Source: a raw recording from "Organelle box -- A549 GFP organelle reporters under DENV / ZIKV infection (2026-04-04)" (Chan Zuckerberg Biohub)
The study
Live A549 human lung adenocarcinoma cells, each well carrying one of seven GFP-tagged organelle markers, were imaged in 3D every 6 h on a spinning-disk confocal, uninfected or infected with Dengue or Zika virus. For this marker there is one well per condition, with nine fields each.

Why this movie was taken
It is one field of the Dengue well (D5), part of a systematic collection and not chosen for what it shows. Left panel: GFP-tagged PEX3, a peroxisome marker, as the archive's maximum projection, which may not span the cells' whole depth; shown with gamma 0.7 and fixed contrast, so the brightest parts can saturate. Right panel: label-free phase of the same field, one plane, reconstructed from brightfield. Five frames, at 0, 6, 12, 18 and 24 h after the first; filming began a few hours after virus was added, dose not given. Scale 0.352 µm per pixel. No channel reports which cells are infected. Cells can move, divide or detach unseen between frames. No correction for bleaching, drift or focus was added.

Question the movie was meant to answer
Do the amount, brightness or distribution of the peroxisome marker, or the cells' number and appearance in phase, change over 24 h in the Dengue-infected well, and how does this compare with the uninfected and Zika wells?

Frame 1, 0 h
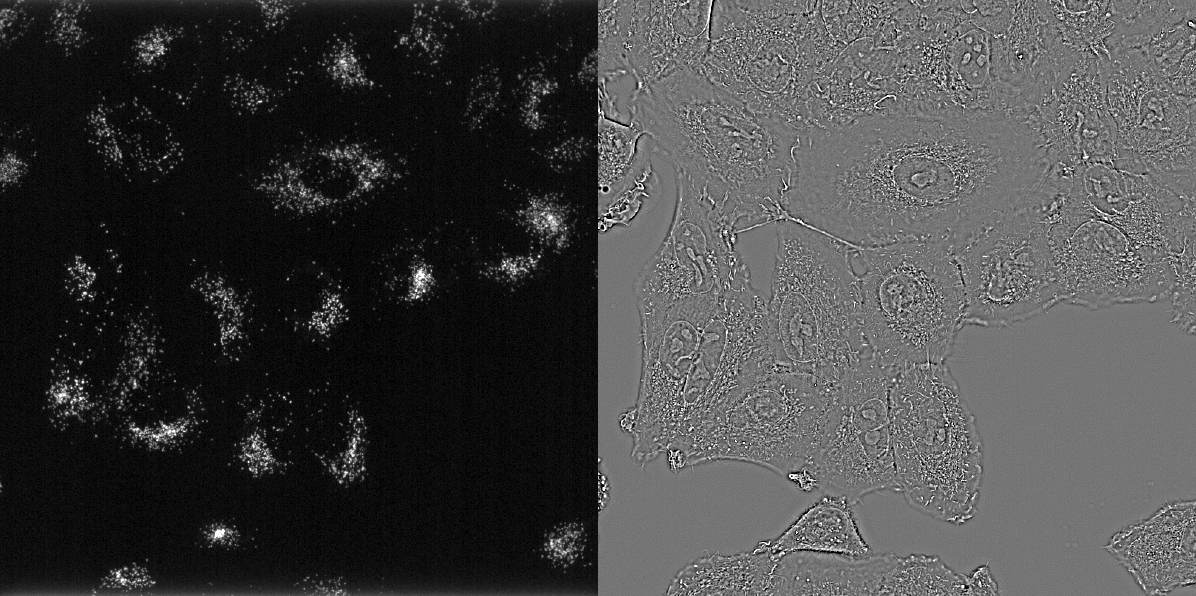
These A549 cells are lung epithelial tumour cells carrying GFP-tagged PEX3, a peroxisomal membrane protein that docks PEX19 so that other membrane proteins can be inserted. Peroxisomes shorten very-long-chain fatty acids, help make ether lipids, handle hydrogen peroxide and host some of the antiviral adaptor MAVS. Dengue replicates on remodelled ER membranes near the nucleus, and in other work flavivirus capsid bound PEX19 and peroxisome numbers fell. The experiment asks whether that loss, or a redistribution, appears here over 24 h.

A few hours after virus was added, the population looks largely healthy. Cells are flat and spread, joined in a sheet with open gaps, and have clear nuclei and nucleoli; only a few small rough bodies at the margins hint at damage or debris. PEX3 marks many separate puncta per cell, as expected for individual peroxisomes, mostly gathered beside the nucleus in patches or crescents, probably where microtubules converge. In the large spread cell they ring the nucleus. The small cell below the sheet has a compact bright cluster, though its peroxisomes may simply overlap in projection. Marker level already varies between neighbours, and this cannot identify infected cells. This is an early post-exposure state, not an uninfected baseline.

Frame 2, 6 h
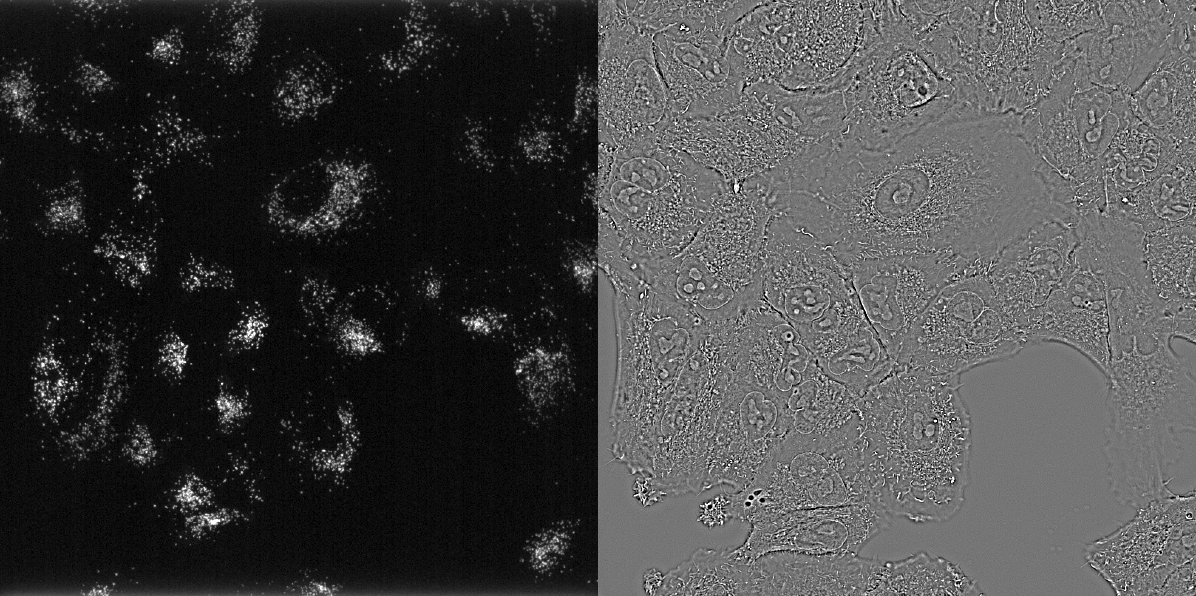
The population is still growing and spreading, with no sign of virus-induced collapse. More, mostly smaller cells now pack the interior of the sheet, and the gap beside the large spread cell has closed. Division and inward migration could both explain this, though no mitosis is caught and 6 h is too long to trace every cell. Beside the open space, a very thin cell carrying its own broad, loose peroxisome patch now stretches from the sheet to the separate cells opposite, so whole cells, not only their margins, are moving into free ground.

PEX3 still marks discrete puncta at broadly similar brightness, so there is no clear peroxisome loss. Instead, their arrangement follows cell shape: packed cells hold compact juxtanuclear patches, while the large cell's ring has become lopsided, with most puncta on one side of and below the nucleus. That probably reflects microtubule or cell-polarity rearrangement. The small cell below the sheet has apparently flattened against its neighbours, and its tight cluster has opened into an elongated patch, supporting simple crowding earlier. None of this requires infection.

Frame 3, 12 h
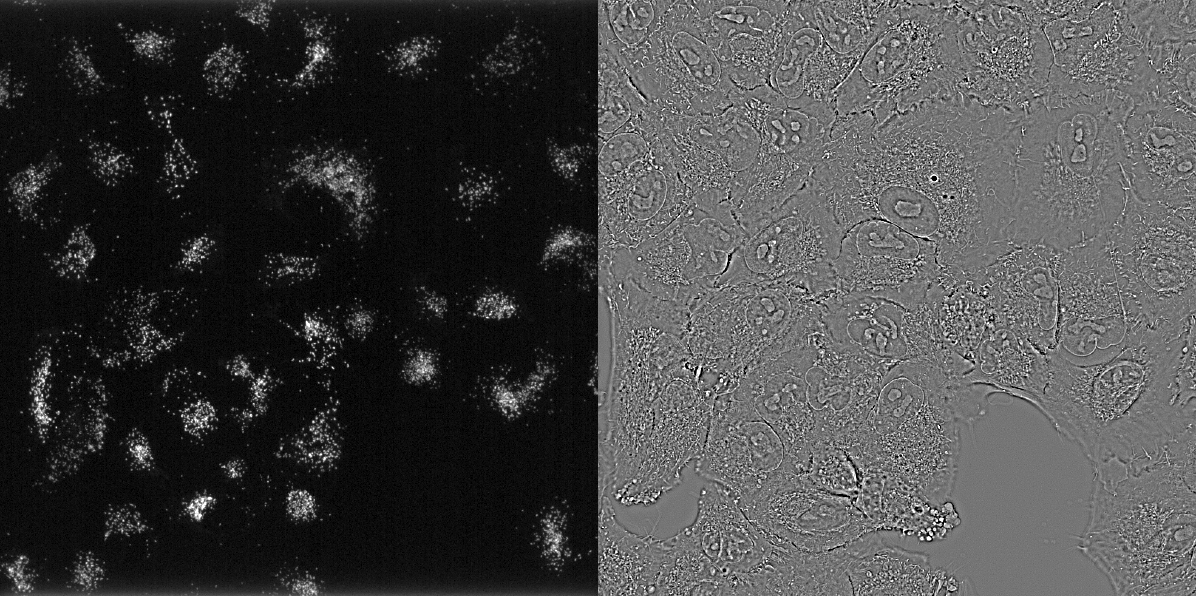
The sheet is still filling in: cells crowd its interior, neighbours press into territory the large spread cell held, and the open space beside the sheet has shrunk as cell margins advanced. Growth and migration could both contribute, though no division is caught. The large cell now covers less area, its nucleus lies near its lower border with a neighbour tucked against it, and its peroxisomes have swung from beside and below the nucleus to an arc above and beside it. That fits reorganisation of the microtubules around a displaced nucleus.

PEX3 remains punctate, with no consistent dimming or loss. Patches vary from tight to loose between neighbours. The small lower cell's patch has shortened again into a blunt cap on its nucleus, although the cell itself is still flat and spread. Overall cell shape therefore cannot be the only thing setting how tightly peroxisomes gather; transport along microtubules probably contributes.

One change could signal damage: at the lower sheet edge, a rough cell margin now ends in a cluster of rounded blebs. The compact, ball-like peroxisome group just behind them suggests a cell that is retracting or dying, rather than loose debris. A second small contracted cell with sparse PEX3 lies close by. One such site is no evidence of a Dengue effect.

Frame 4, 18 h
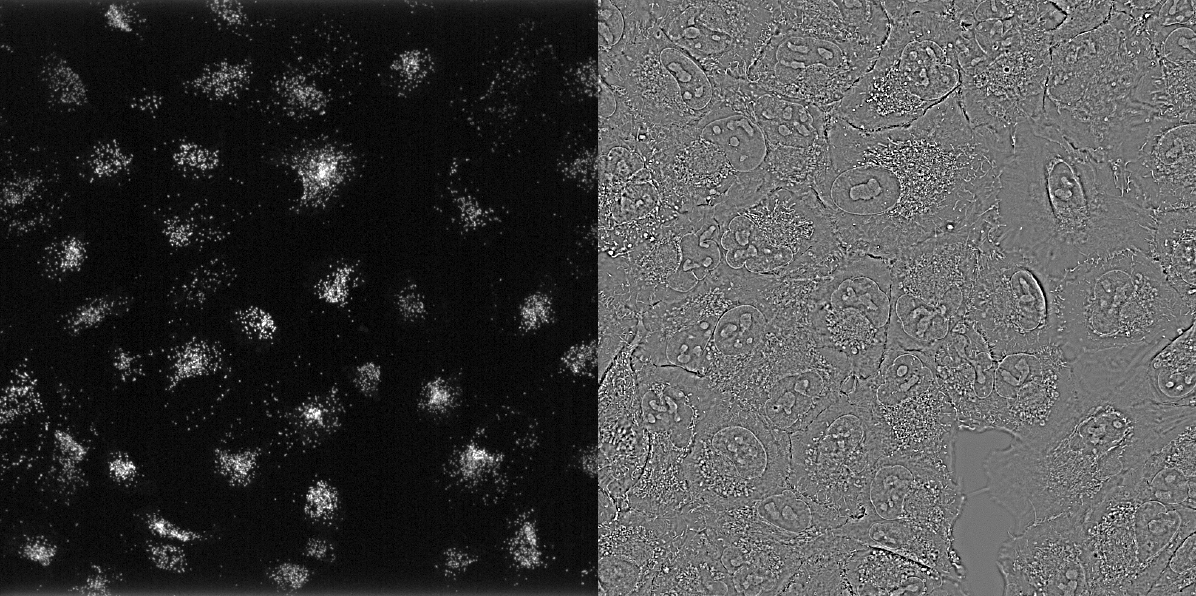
The sheet has nearly closed the open space: its lower edge and the cells opposite have advanced, leaving only a narrow channel, a few per cent of the field. Cells remain largely flat with clear nuclei and nucleoli, so the population shows no widespread cytopathic effect. Migration, spreading and growth probably all contribute, though no division is caught.

The large cell has moved its peroxisomes again. Its nucleus now lies to one side, and the former arc has drawn into a dense patch beside it, with puncta thinning outward; half of its PEX3 signal now sits in about two-thirds of the area it took at 12 h. Several other cells have a similar bright core and scattered halo, probably peroxisomes gathered around a microtubule-organising centre. Neighbours with loose, sparse puncta persist, so PEX3 shows no consistent loss or clustering attributable to Dengue.

The bleb cluster at the lower edge is gone, leaving only a small beaded fringe on the channel margin, while a compact peroxisome patch lies nearby in an apparently intact cell. If that is the same cell, it blebbed while retracting and then spread again, which would weaken the 12 h suspicion of death; a cell detaching unseen remains possible.

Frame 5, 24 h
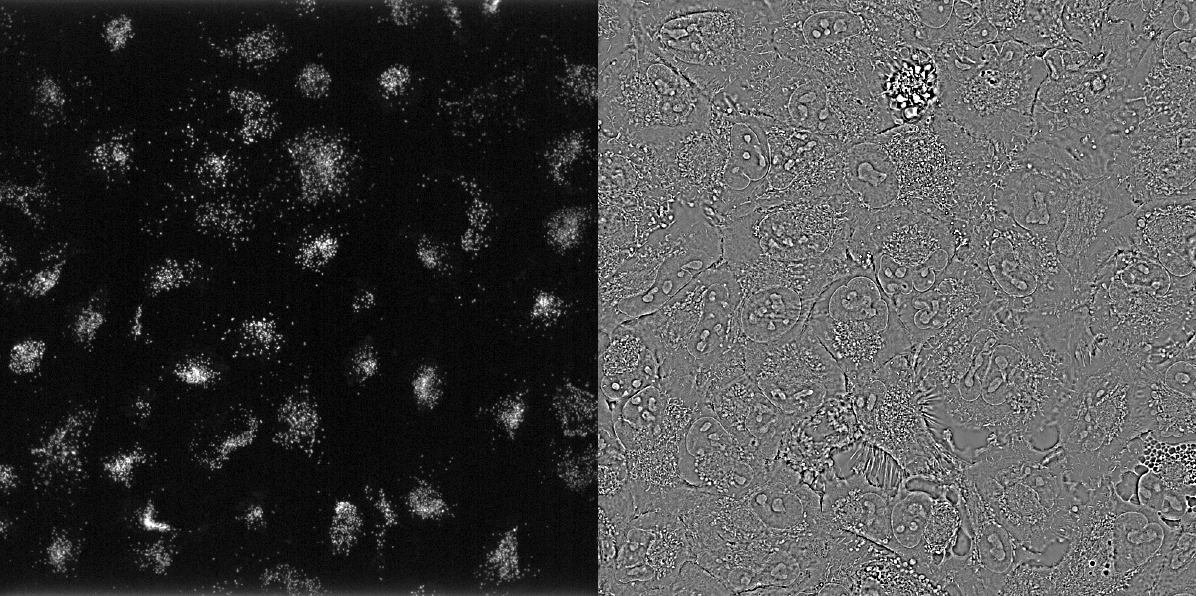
The population stays largely intact and has nearly filled the channel, but the first convincing cell damage now appears. Near the top of the sheet, where an intact flat cell lay 6 h earlier, one cell has rounded into a coarse, blebbed ball with its PEX3 in a compact round patch; this looks like apoptosis-like death rather than smooth mitotic rounding. At the lower edge of the field, another cell is packed with a foam of large clear vesicles, with a few PEX3 puncta among them. In the lower centre, cells have pulled apart across a small gap, leaving taut retraction fibres; a cell bordering it has coarse, beaded cytoplasm and its peroxisomes pressed into a strip along its edge. Dengue could cause such damage, but so could crowding or normal turnover, and nothing identifies infected cells.

PEX3 remains punctate in most cells, including some beside the damage. The large cell's dense patch has loosened into a broad cloud beside its nucleus, so its clustering was reversible. That is a change in one cell: across the field, the brightness of single puncta is unchanged and total signal has not fallen, which gives no sign of general bleaching or dispersal. This field shows no clear peroxisome loss over 24 h; attributing any change to virus needs the uninfected and Zika wells.

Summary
PEX3 sits in the peroxisomal membrane and helps insert other membrane proteins, so its puncta report where peroxisomes are, not how well they work. Microtubules probably set that arrangement; in mammalian cells peroxisomes move on them by kinesin and dynein [PMC5888202]. At 0 h, flat A549 cells formed an open sheet, with about a quarter of the field free and peroxisomes beside or around their nuclei. By 6 h, smaller cells packed the interior, and by 18 h growth, migration and spreading had probably combined to leave only a narrow channel. The large cell's ring became lopsided at 6 h, an arc at 12 h, a dense patch at 18 h and a looser cloud at 24 h, so its clustering was reversible. A cell margin blebbed at the lower edge at 12 h; by 18 h an apparently intact cell lay there, though its identity is uncertain. At 24 h one cell had rounded and blebbed, another was full of large vesicles, and lower-central cells had pulled apart, while most of the sheet stayed intact.

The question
Partly. In this field PEX3 stays punctate, and neither the brightness of single puncta nor the signal per cell-covered area falls (about +4% from 0 to 24 h). Patches rise from about 31 to 48 as cells fill the field, most obviously from 0 to 12 h, but the signal does not become more concentrated overall. A second Dengue field behaves alike. In two uninfected fields signal per covered area fell by about 6% and 23%, so Dengue shows no loss beyond control variation. Both uninfected fields kept filling and looked largely healthy at 24 h, as did most of the Dengue sheets, though each Dengue field held a few rounded or blebbed cells. The two Zika fields differ more: 12–30% stayed open at 24 h, many cells were rounded or vacuolated, and in one, PEX3 looked coarsely clumped in some cells and fell about 16%. Starting densities differ, with one well per condition and only two fields of each compared, so these differences could be well effects. Nothing shows which cells are infected.

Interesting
First, the large cell's peroxisomes shift as its nucleus becomes off-centre, and phase granules share their side in all five frames. This suggests cell-wide organelle polarisation, probably around the microtubule-organising centre. I am confident of the shift, not the cause. Imaging every few minutes with labelled microtubules, with and without nocodazole, would test it.

Second, sparse, dim PEX3 patches persist beside bright ones, including toward the upper right from 12 to 24 h. Similarly uneven cells occur in the uninfected well, so variable tagged-PEX3 expression is the simplest explanation; infection-linked loss is possible, and in other work Zika capsid lowered peroxisome abundance in A549 cells even when it could not bind PEX19 [PMC8874546]. Confidence in a viral cause is low. Staining viral NS3 alongside endogenous PMP70 or catalase would separate them.

Third, the damaged cells at 24 h differ: one is rounded and blebbed with compact PEX3, another vesicle-filled. These may be separate death routes; Zika can cause vacuolating, paraptosis-like death in other work [PMC9555206], and similar rounded and vacuolated cells are commoner in the Zika fields here. Confidence is low. Caspase and membrane-integrity reporters with viral staining, across all wells, would test this.

